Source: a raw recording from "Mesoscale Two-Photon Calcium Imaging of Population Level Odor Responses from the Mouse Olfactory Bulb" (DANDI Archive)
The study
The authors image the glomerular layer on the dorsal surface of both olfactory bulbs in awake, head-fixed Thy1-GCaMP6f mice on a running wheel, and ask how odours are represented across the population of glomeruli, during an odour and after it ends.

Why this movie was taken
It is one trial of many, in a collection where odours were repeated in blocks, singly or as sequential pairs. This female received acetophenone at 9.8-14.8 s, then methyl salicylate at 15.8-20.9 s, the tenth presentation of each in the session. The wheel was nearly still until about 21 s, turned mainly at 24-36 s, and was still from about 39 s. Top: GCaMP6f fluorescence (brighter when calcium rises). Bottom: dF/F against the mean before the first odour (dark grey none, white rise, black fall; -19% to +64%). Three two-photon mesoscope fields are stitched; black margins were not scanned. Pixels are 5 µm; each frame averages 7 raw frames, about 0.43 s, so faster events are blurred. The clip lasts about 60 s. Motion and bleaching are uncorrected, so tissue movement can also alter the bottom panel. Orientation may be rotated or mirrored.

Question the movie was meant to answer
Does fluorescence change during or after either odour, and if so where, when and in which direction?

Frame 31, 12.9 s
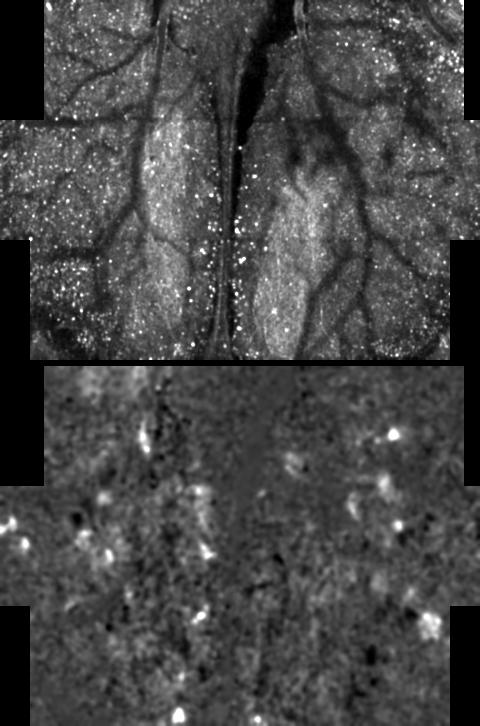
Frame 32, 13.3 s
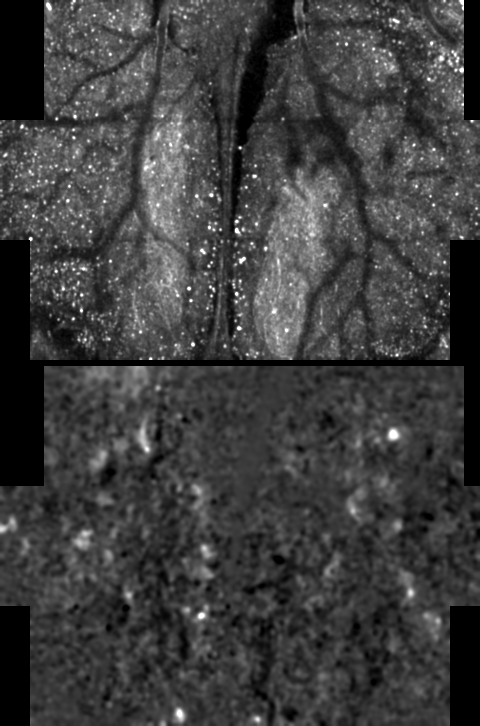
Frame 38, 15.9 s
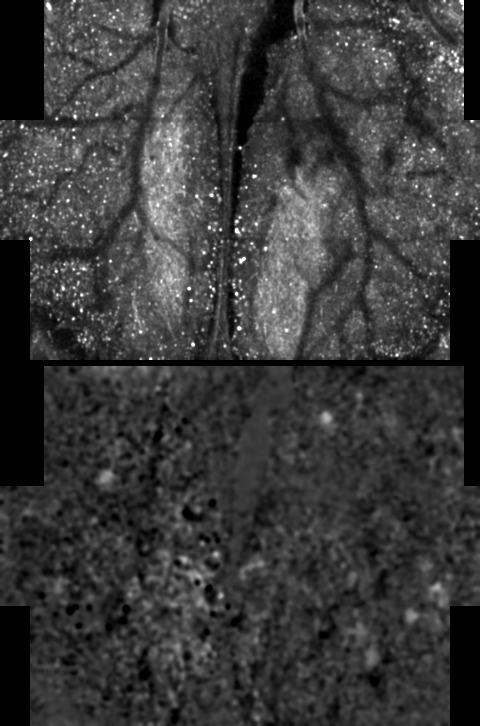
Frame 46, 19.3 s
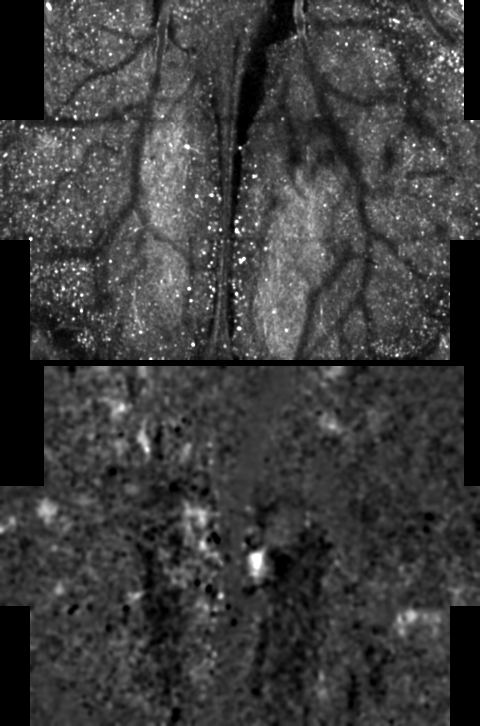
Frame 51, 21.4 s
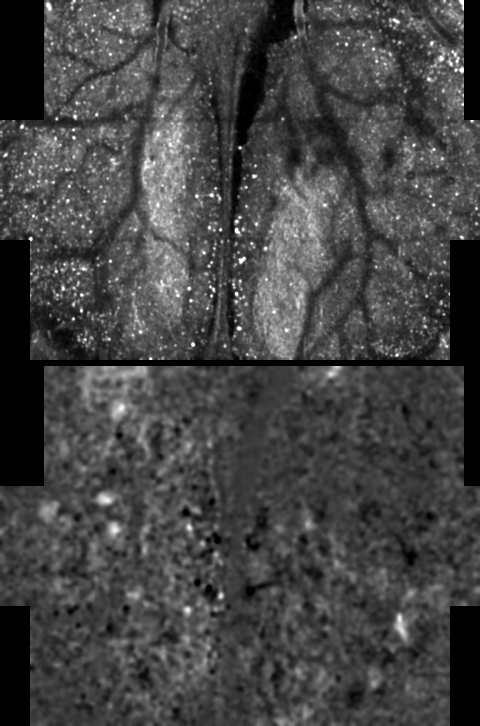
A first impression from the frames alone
Bilateral fall in band calcium while sparse glomeruli are excited, stronger for acetophenone than methyl salicylate. Seen: both bands darken during acetophenone (clear at 11.6 s) while compact sites light up. They dim again, less steadily, at 16.7-17.1 and 19.3 s during methyl salicylate. The notes measured about 8 and 5%, then 4-8%, without measurable in-plane shift. The same direction was noted in another trial of this mouse. Established: GCaMP6f here is mainly in mitral and tufted cells, and interneurons inhibit their dendrites. Inference: output-neuron dendrites lose ongoing activity during odour, so a few excited glomeruli may coexist with broad suppression. Lost excitatory drive, a breathing change, or a blood-volume shadow could look similar.

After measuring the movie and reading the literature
Odours dim a smooth zone between glomeruli
In both acetophenone trials available, from one awake mouse, a few input units of the olfactory bulb lit up while two smooth bands beside the midline, probably the layer of output-cell side branches, dimmed within about half a second; whether cells became quieter or the tissue moved in depth is not settled.

The tests that would settle this could not be run: no depth reading, breathing record, blank-air trial or reference colour is in the supplied clips.

A flat plane through the convex olfactory bulb cuts deepest at its apex. The two apical zones here are bright, smooth and without glomerular outlines, suggesting the external plexiform layer, where mitral and tufted cells spread side dendrites. This identity is inferred from appearance.

The acetophenone dimming is measurable. The left band averaged -6.0% and the right -3.8%, while lateral and left-anterior tissue stayed near zero or rose; the right medial strip fell 2.4%. After removing fluctuation shared with lateral tissue, 18 of 22 band-frames fell below -2 SD, against 2 of 134 quiet ones. Methyl salicylate gave -4.2 and -4.1%, less steadily: 10 of 20 band-frames. The claim that acetophenone acts more strongly fails on the right. The right band had also begun sliding before the odour.

A second trial of the same mouse showed a larger acetophenone fall, -12.8 and -12.1%. So it appears in 2 of 2 acetophenone trials, in one mouse. There, both bands fell about 11 points in one 0.4-s frame as glomeruli rose, and recovered just after odour off; most vessel dimming came about 1.5 s later. Blood volume therefore poorly explains the fast fall, though it may add later. The methyl salicylate fall there was small and partly shared with lateral tissue.

Axial movement is the strongest rival. In-plane shift was about 0.1 pixel and the left fall deepened inward, but the right fall and both methyl salicylate falls faded inward, pattern similarity declined, and in the second trial it declined in lateral tissue too. Averaging and display scaling would not produce a reversible 5-s fall; uncorrected motion could.

The fall was absent in 4 of 4 movies from two other mice, three with methyl salicylate and one with allyl sulfide. None had acetophenone, and two included running. It is therefore not a general response to odour; odour, animal, depth and state are untangled by none of these clips.

Suppressed mitral/tufted glomeruli in awake mice are known, and the source paper reports glomeruli suppressed during odours. The nearest paper opened, Blauvelt and colleagues, assigned a diffuse rise to side dendrites and could not image them awake because of motion. What remains new is a fall in that presumed layer. Its cause is untested: inhibition, the first reader's preference, and lost excitatory drive, favoured by glutamate imaging in glomeruli, are both open.

Averaging all ten repeats and the single-odour trials in the raw session, after motion correction, would be the next test.

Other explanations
1. Axial movement, for example from altered breathing: about 22%. For: depth unmeasured; bright spots in bands drop 6-13% in ace; in rec_16120034 pattern correlation also falls in lateral tissue (R 0.960 to 0.839) though activity change could do this too; R ace and both MS falls fade inward. Against: small in-plane shift, L ace deepest inward, most nearby tissue flat or rising. Running brightened every region, so it does not discriminate.
2. Blood-volume shadow as main cause: about 8%. For: vessels dim most in rec_16120034 (-14.5, -18.8%), and right vessel dimming begins early (-7.5%). Against: bulk of vessel dimming lags by about 1.5 s; band fall is one frame and recovers at offset. In the main movie vessel timing is not clean. It probably contributes later.
3. Shared sniff or arousal fluctuation: about 7%. For: bands and lateral tissue correlate at rest (0.38-0.72 across pairs); all dip at 3.9 s. Against: lateral-regressed residual still -5.6 (L), -4.4% (R) in ace. A breathing change acting only on the bands is not excluded.
4. Noise, bleaching, scaling: about 3%; recovery, quiet windows and the second ace trial speak against it.

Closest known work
Nearest opened: PMC3610170 (Blauvelt 2013; passages). Same: mitral/tufted calcium, awake versus anaesthetised, diffuse signal assigned to EPL lateral dendrites. Differs: the diffuse signal is a rise, larger under anaesthesia; they could not get multiphoton EPL responses in awake mice because of motion, which is also this movie's main weakness. Left as new: a fall in a presumed EPL zone in an awake mouse.
PMC8059884 (passages): awake suppressive calcium responses in 21% of glomerulus-odour pairs, usually with suppressed glutamate input; no evidence of widespread inhibition around excited glomeruli. It also shows weak suppressive glutamate signals on EPL lateral dendrites (Fig 1F caption). Differs: mainly glomeruli; glutamate rather than calcium in EPL.
PMC11908152 (preprint, passages): awake GCaMP6f glomeruli, excitation and suppression in one field; glomerular tufts, not EPL.
PMC13116878 (passages): basal activity map in awake glomeruli permits graded decreases.
PMC4219419 (passages): no match found.
PMC6474342: not in the open collection; known through citations only.
PMC13066794 (source): glomerular suppression.

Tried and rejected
- Bright-spot intensity as an axial gauge: first version was biased by picking spots on the baseline; re-picked on late frames it rests on 15-45 spots that may dim with their surroundings. Not decisive.
- Pattern correlation: drifts regardless of band dimming; not decisive.
- Core-versus-rim: supports a uniform fall only for left-band ace; otherwise neutral or against.
- Main-movie vessel timing: noisy (left vessels -2.3, -6.7, -1.3, -5.7% in successive bins), so timing rests on rec_16120034 alone.
- Ace stronger than MS: not on the right in the main movie, clear in rec_16120034. MS always came second, so odour and order are confounded.

